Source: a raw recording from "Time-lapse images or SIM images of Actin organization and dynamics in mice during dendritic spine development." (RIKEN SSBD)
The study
Dissociated mouse hippocampal neurons co-express Lifeact-EGFP (F-actin probe) and tagRFP-tagged VASP, an actin regulator, or a VASP deletion or mutant. They are filmed before, during and after transient latrunculin A, which sequesters actin monomers.

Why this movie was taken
It is one of five recordings, one per construct; unmutated VASP, also drug-treated, is the reference, and there is no untreated movie. Here VASP has a mutated G-actin-binding (GAB) site. Four panels show the same field of dendrites: top left, Lifeact-EGFP; top right, tagRFP-VASP GAB mutant; bottom left, an unidentified label, probably a cell-filling volume marker; bottom right, merge of Lifeact (green) and tagRFP (magenta), overlap white. Channel identities are inferred. Each panel is 82 µm wide (0.16 µm per pixel). There are 47 frames at a listed 81.7 s, nominally 0 to 63 min, but true spacing and pauses are unverified. Dose, drug addition and washout times, and culture age are unknown. Single plane or projection is unknown. Contrast is fixed separately for each channel, without bleach correction, so brightness cannot be compared between panels or movies. Black margins probably come from drift alignment.

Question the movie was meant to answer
How, if at all, do F-actin and the GAB-mutant VASP in dendritic spines change across transient latrunculin A treatment?

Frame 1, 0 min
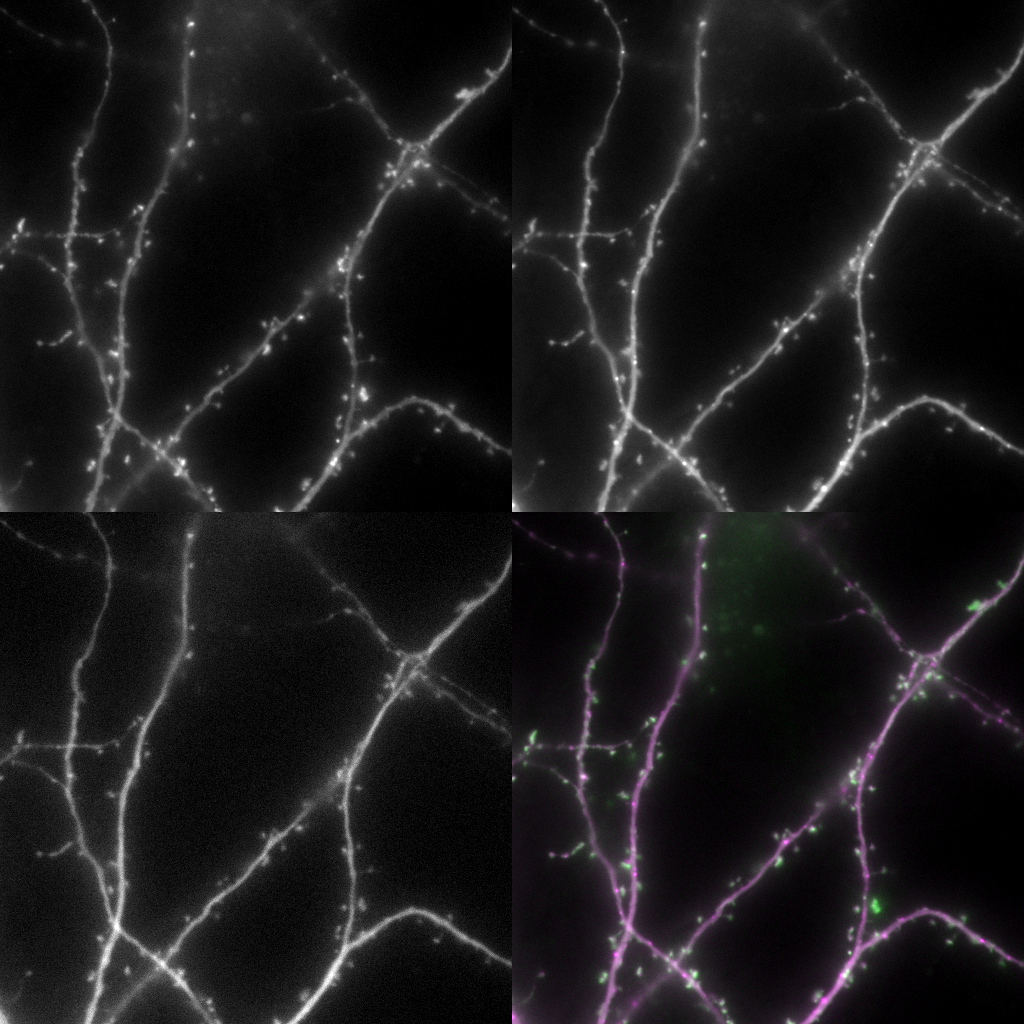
These hippocampal dendrites carry spines, the small protrusions that usually receive excitatory synapses and are built on actin. In other work, most spine F-actin turns over within about a minute: monomers add at barbed ends, mostly near the membrane, and leave elsewhere, so a steady shape depends on constant monomer supply. VASP tetramers bind filaments through their FAB site, hold barbed ends and feed them G-actin through the GAB site. The mutant should lose that feeding step while keeping its filament-binding and EVH1 targeting domains, although endogenous VASP is probably still present. Latrunculin A will cut the monomer supply, testing how fast spine F-actin falls, whether the mutant leaves with it, and whether both return after washout.

For now the spines look intact and actin-rich, as expected before the drug acts, though its addition time is unknown. Lifeact is concentrated in the heads of many spines, often brighter than the adjacent shaft, whereas the probable volume marker is strongest in the thick shafts and weak in heads, so head Lifeact reflects F-actin enrichment rather than volume. The GAB mutant fills the shafts, with scattered puncta, and also reaches spine heads, but the merge shows it is relatively less head-enriched than Lifeact. Much of it may therefore be soluble, possibly from overexpression.

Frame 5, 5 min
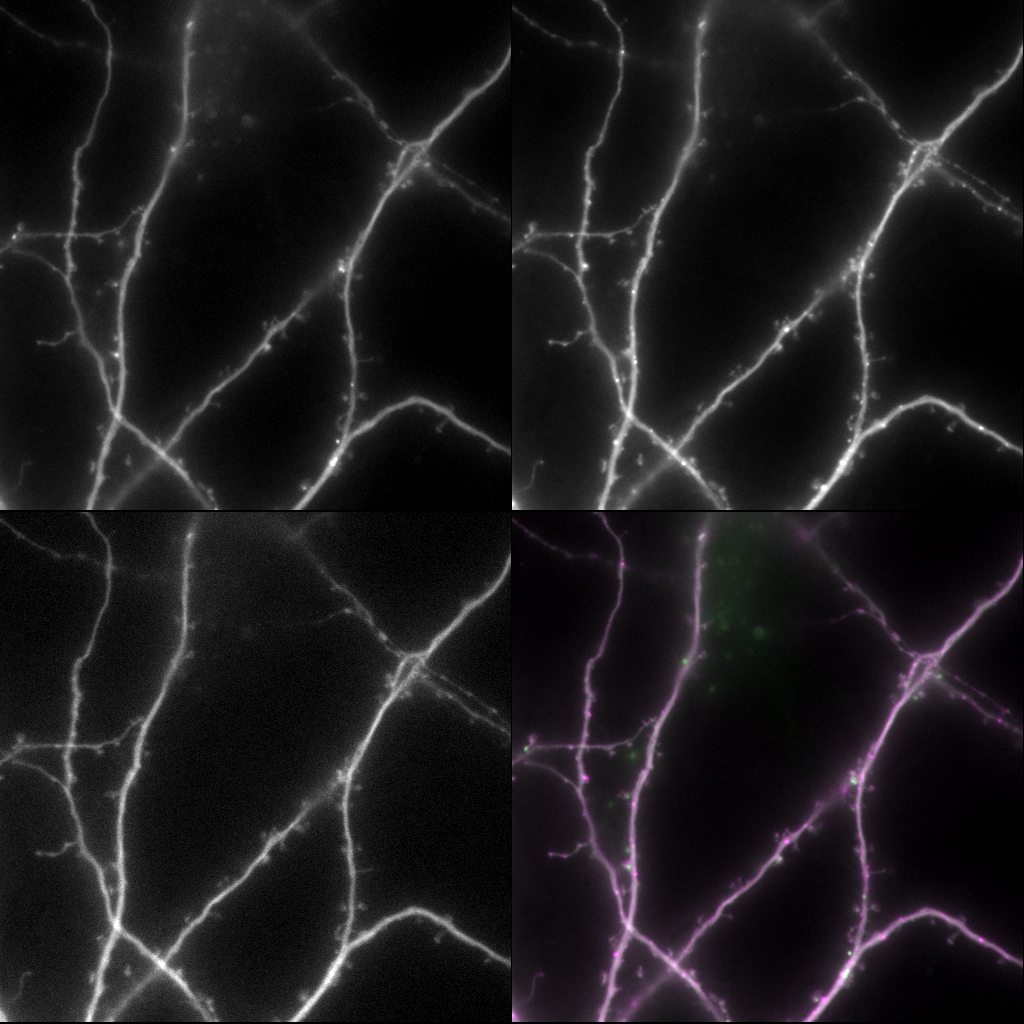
Latrunculin A has probably taken effect: spine F-actin collapses abruptly. Lifeact stays concentrated in heads through about 3 min, halves by 4 min and is down by about two thirds at 5 min in well-separated heads, where it is now hardly more concentrated than the volume marker. Sequestered monomers can no longer replace subunits leaving filaments, so fast-turnover head networks go first. Shaft Lifeact becomes smoother and at 4 min brightens by about a fifth while the volume marker gains only a few percent, so some probe released from the heads probably diffuses back. By 5 min the volume marker and mutant have brightened in the shafts too, so the later gain is largely shared by all labels. Lifeact also binds G-actin, so none of it need be new shaft F-actin.

Many protrusions remain in the volume marker, but their heads lose roughly a third of its signal, so heads shrink as well as lose actin. A slight focus change may contribute, but cannot explain the larger loss of Lifeact.

The GAB mutant weakens in heads only about as much as the volume marker, so its fall mostly reflects smaller heads and is weak evidence that F-actin was holding it there. Its shaft puncta persist and may be held by EVH1 partners or be aggregates. A few heads and spots keep strong Lifeact, perhaps more stable filaments.

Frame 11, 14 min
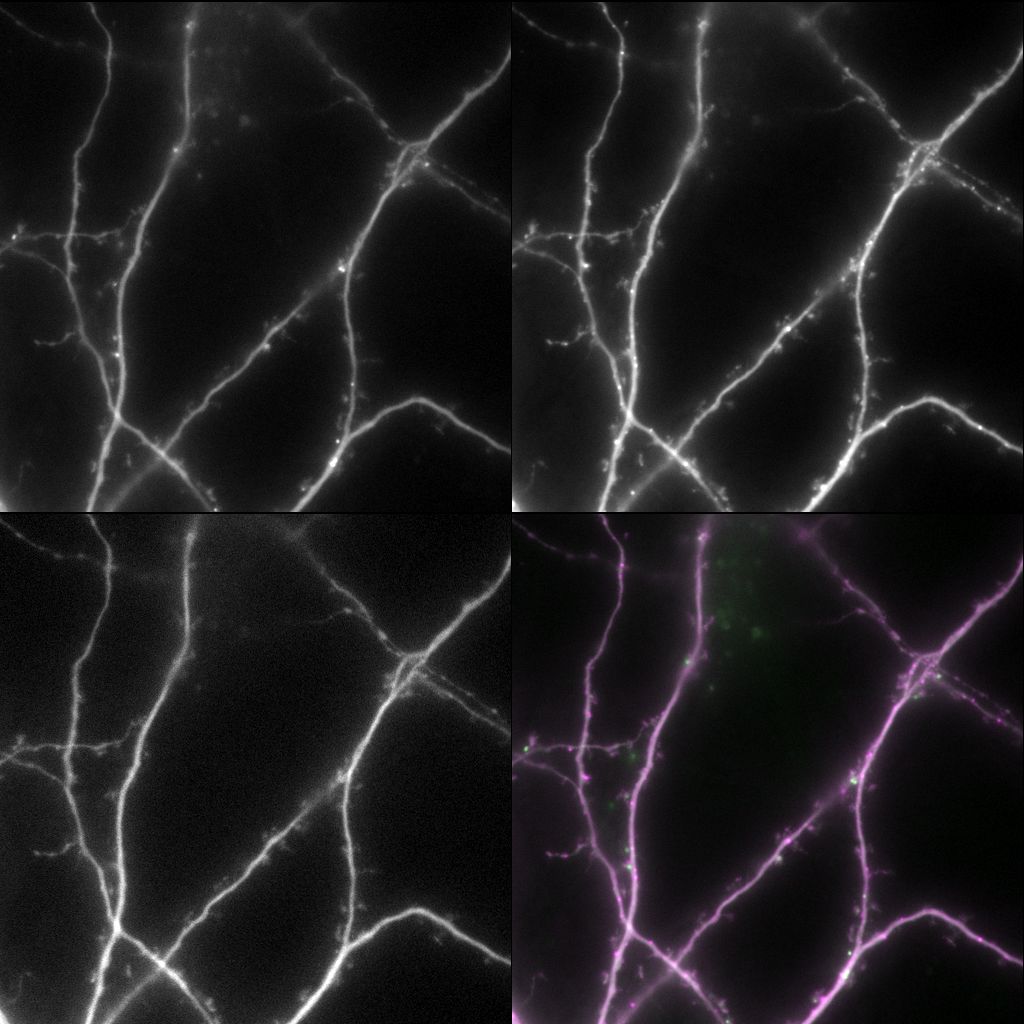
The spines settle into an F-actin-depleted state, with no clear recovery by 14 min, so latrunculin A is probably still limiting the monomer supply. After the abrupt loss before 5 min, Lifeact stays low in most heads, while its shaft signal dims only slowly. That slow dimming could be bleaching as much as further depolymerization. The few strong Lifeact foci persist in the same places for the whole interval, which fits slow-turnover filaments, although probe aggregates are possible.

Many protrusions remain in the probable volume marker but look small and irregular, and one thin side process becomes more beaded. Membrane and adhesions to partners probably hold them out after most of the actin support has gone.

The GAB mutant keeps its shaft puncta and marks small foci on several protrusions where Lifeact is weak. Some of it therefore probably stays through EVH1 partners or self-association rather than abundant F-actin, so its earlier loss from heads was only partial.

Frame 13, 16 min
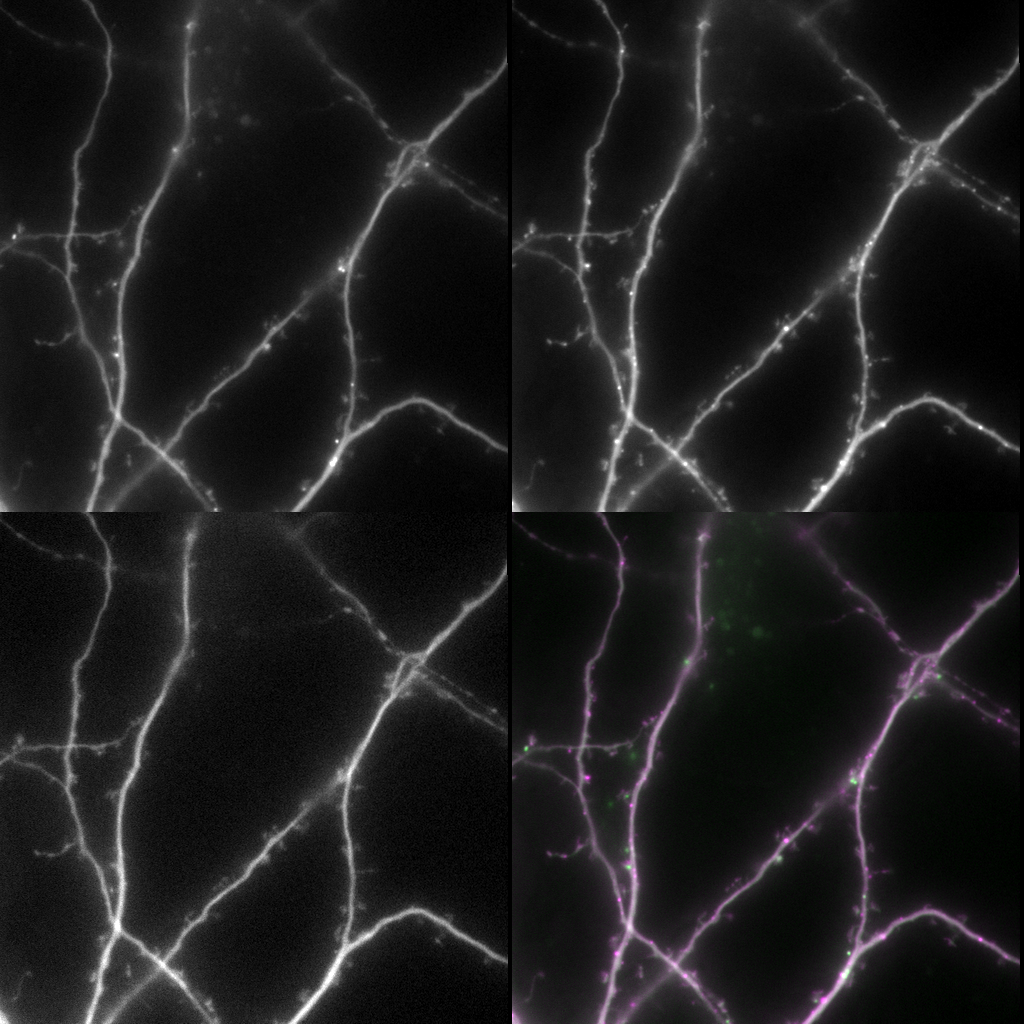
The spines stay in the F-actin-depleted state, with no convincing return of Lifeact to most heads by 16 min. Monomer supply therefore probably remains limiting, or has been restored too recently for filaments to rebuild. The few strong Lifeact foci hold their positions, again fitting slow-turnover filaments or probe aggregates.

The main change is in the GAB mutant, whose diffuse shaft signal drops by about 14% between 14 and 16 min, while shaft Lifeact holds and the probable volume marker loses only about 4%, so the dendrites are not simply thinning. The drop begins abruptly after some ten minutes of steady or rising signal, which gradual bleaching would not produce. The recordings of unmutated VASP and of the three other constructs show the same step at the same point, even when VASP lacks EVH1 or EVH2. It therefore probably comes from the procedure, perhaps a solution change or altered imaging, and says nothing specific about the mutant leaving the shafts or being degraded.

The puncta and the small foci on protrusions persist, which supports a bound or self-associated pool that does not need abundant F-actin. The small irregular protrusions keep their shapes, so the remaining membrane and adhesions still hold them out.

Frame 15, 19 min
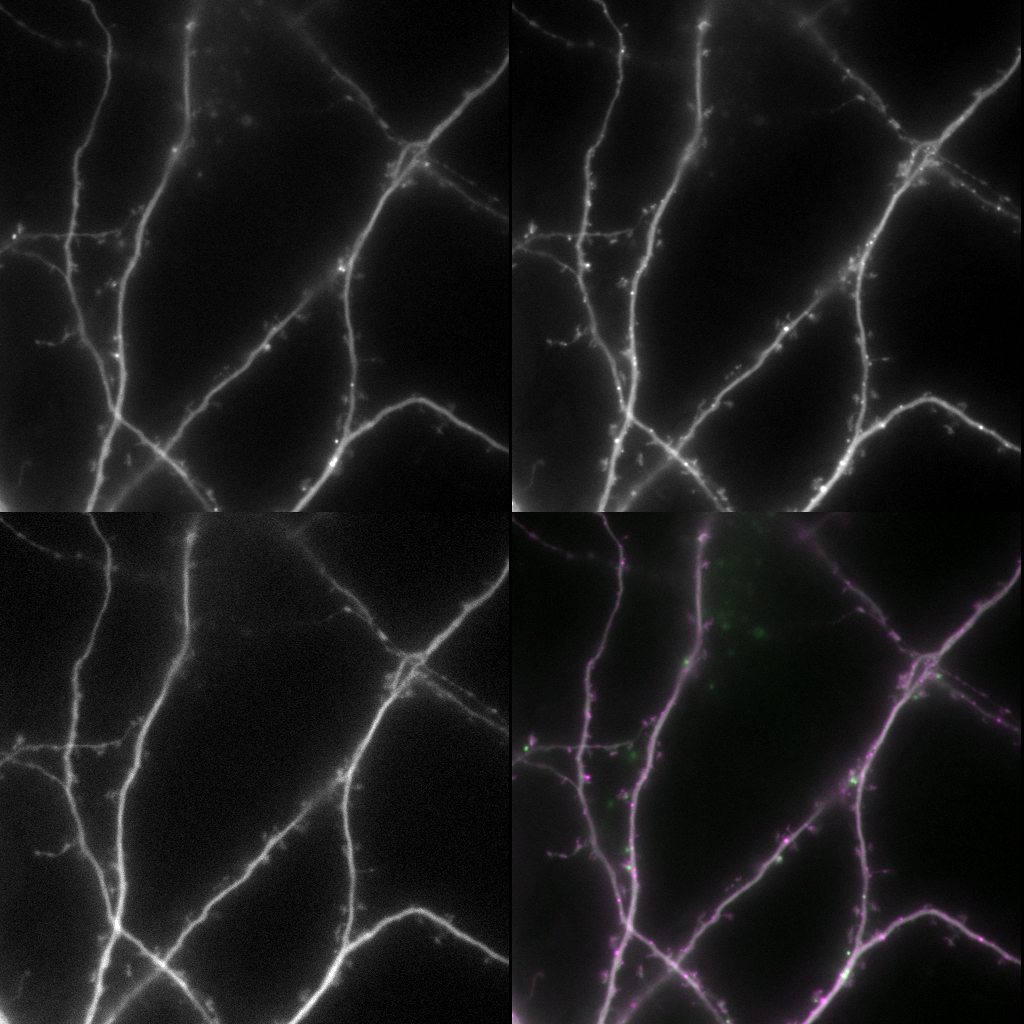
The spines remain in the F-actin-depleted state, with no clear recovery by 19 min. Lifeact does not re-concentrate in most heads. Its shaft signal falls by about 13%, but the GAB mutant and the probable volume marker fall by about as much, so this is a shared focus, illumination or dendrite-thickness change and not further actin loss. In other work, most spine actin turns over within about a minute, so a fully restored monomer supply would probably begin rebuilding the head networks within this interval. Latrunculin A is therefore probably still sequestering monomers, although the washout time is unknown.

The mutant's head signal edges up relative to the volume marker by 19 min, while head Lifeact is almost unchanged. The shift is small, but if real it means the mutant is starting to bind in heads before much F-actin has returned.

The brightest mutant puncta keep their places along the shafts through the interval, so they are probably anchored or too large to diffuse far, rather than moving as transport cargo. Only about a third lie on a surviving Lifeact focus, which again argues that abundant F-actin is not what holds most of them; EVH1 partners or aggregation remain possible.

The irregular protrusions neither retract further nor regrow detectably, so what is left of the spines appears stable without most of its dynamic actin.

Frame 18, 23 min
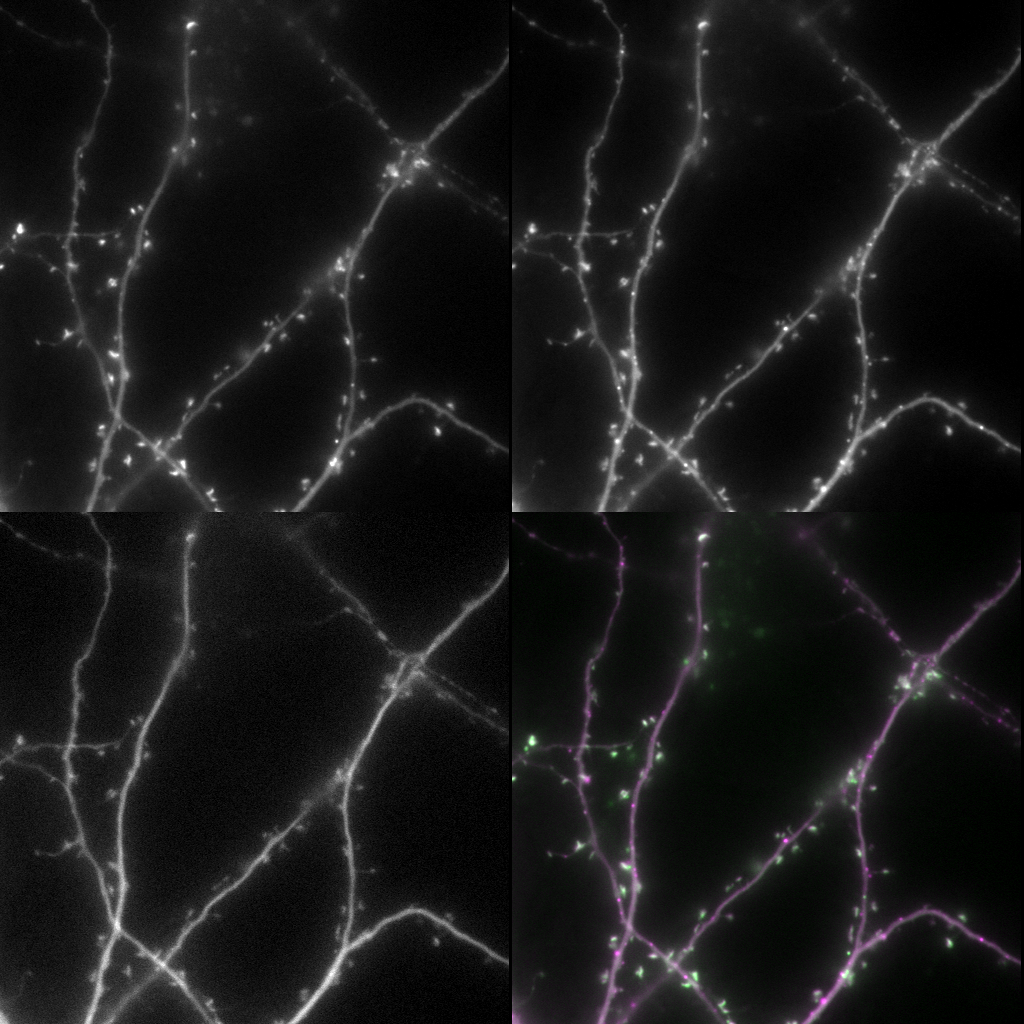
Spine heads rebuild their F-actin, so latrunculin A has probably been washed out and the monomer supply restored. Lifeact is still low in most heads at 21 min, returns to many by 22 min and fills most of them brightly by 23 min. This near-simultaneous return across separate dendrites fits a bath change, and its speed fits the fast turnover known for spine actin. Shaft Lifeact dims over the same minutes, but the GAB mutant and volume marker dim there equally, so this is not evidence that probe has moved from shafts to heads.

The GAB mutant returns to the same heads slightly ahead of the bulk of the actin. At 21 min it already exceeds the volume marker by more than before the drug, and at 22 min it is over halfway through its rise while Lifeact has made about a third of its own. In the unmutated VASP recording the lead is clearer still, with VASP filling heads while Lifeact is low. The mutant's own G-actin binding is therefore probably not needed for recruitment, and abundant filaments are not its only anchor; EVH1 partners, newly growing barbed ends or mixed tetramers with endogenous VASP could hold it. Other nucleators may drive the assembly.

The heads refill on protrusions that survived the drug, and the volume marker begins rising in them after Lifeact does. Existing spines are therefore repolymerizing actin and starting to re-expand, rather than forming anew. Several shaft puncta persist apart from these heads, supporting a separate pool.

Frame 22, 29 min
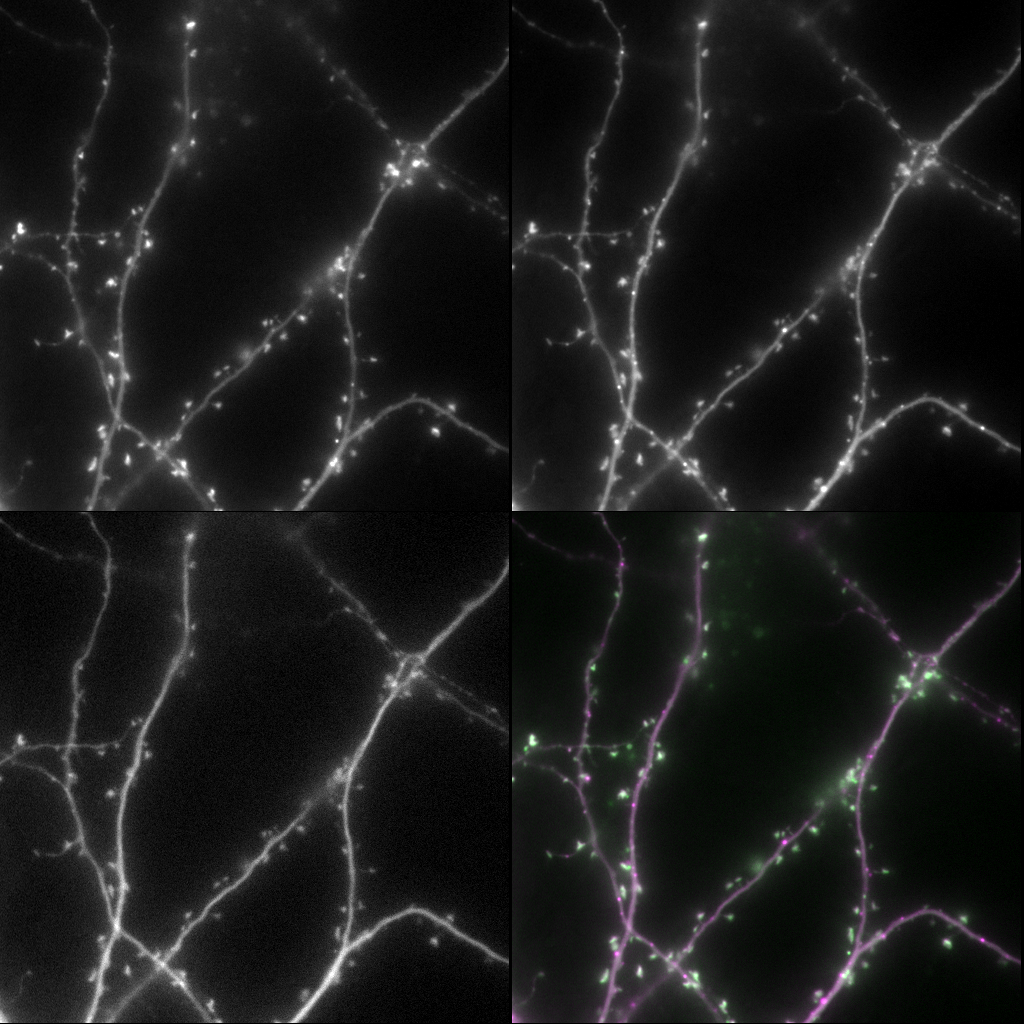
The spines move from rapid F-actin rebuilding into consolidation. Most heads that refilled by 23 min stay strongly Lifeact-positive through 29 min and keep their places, and well-separated heads gain a further fifth or so relative to the shafts, with smaller protrusions along the thin dendrite and near the dendrite crossing still catching up. Assembly and disassembly are therefore probably approaching a new balance. Shaft Lifeact does not dim further: after about 24 min it rises slightly, together with the other two labels, so a shared focus or illumination change is adding to the brightness everywhere.

The heads also refill in volume. The volume marker, still below its pre-drug head level at 23 min, reaches about that level by 29 min. Lifeact rose first, so the rebuilding actin network probably pushes the head membrane back out.

The GAB mutant remains in the refilled heads but does not keep pace: relative to the volume marker its enrichment declines from its peak at about 22 min as heads fill out, though it stays above the pre-drug level. It is again less head-enriched than Lifeact. It evidently can stay with rebuilt actin despite its mutated G-actin site, although this cannot show whether it helps assembly. Its brightest shaft puncta persist in place, so the return of head F-actin has not drawn that pool away.

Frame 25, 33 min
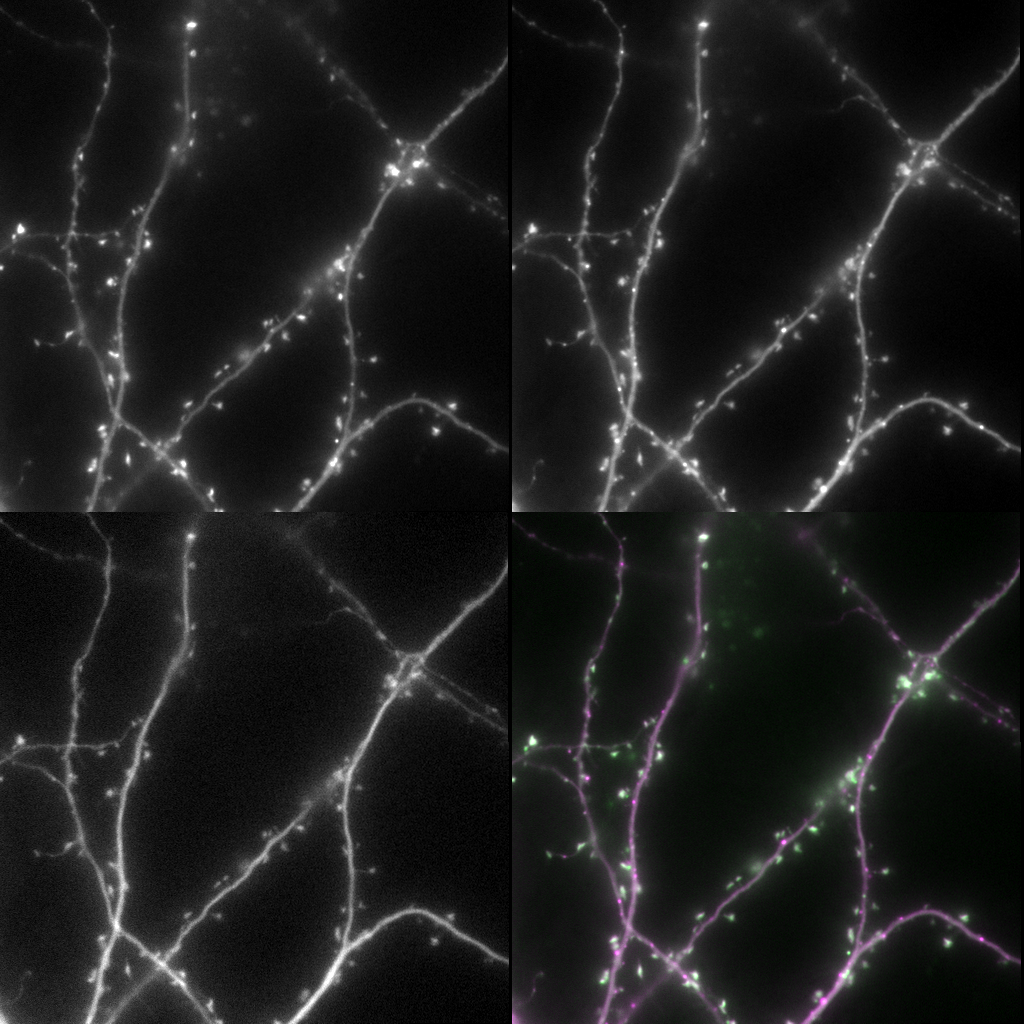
The spines hold a rebuilt steady state: most heads stay strongly Lifeact-positive in the same places from 29 to 33 min, with no further field-wide gain. Filament assembly and loss are therefore probably close to balance again, which implies that monomer supply is sustained and not just briefly restored.

Individual spines still remodel within that balance. One small spine on the dendrite running down from the branch point gains Lifeact, GAB mutant and volume marker together in its head, so it is probably enlarging, not only enriching filaments. By contrast, a head beside the lower-left dendrite becomes narrower and more pointed. Such opposite, local changes fit ordinary actin-driven spine motility better than a drug response, although slight focus shifts could contribute.

The GAB mutant stays in the refilled heads, and its bright shaft puncta remain fixed, so the actin-associated and anchored pools still look separate.

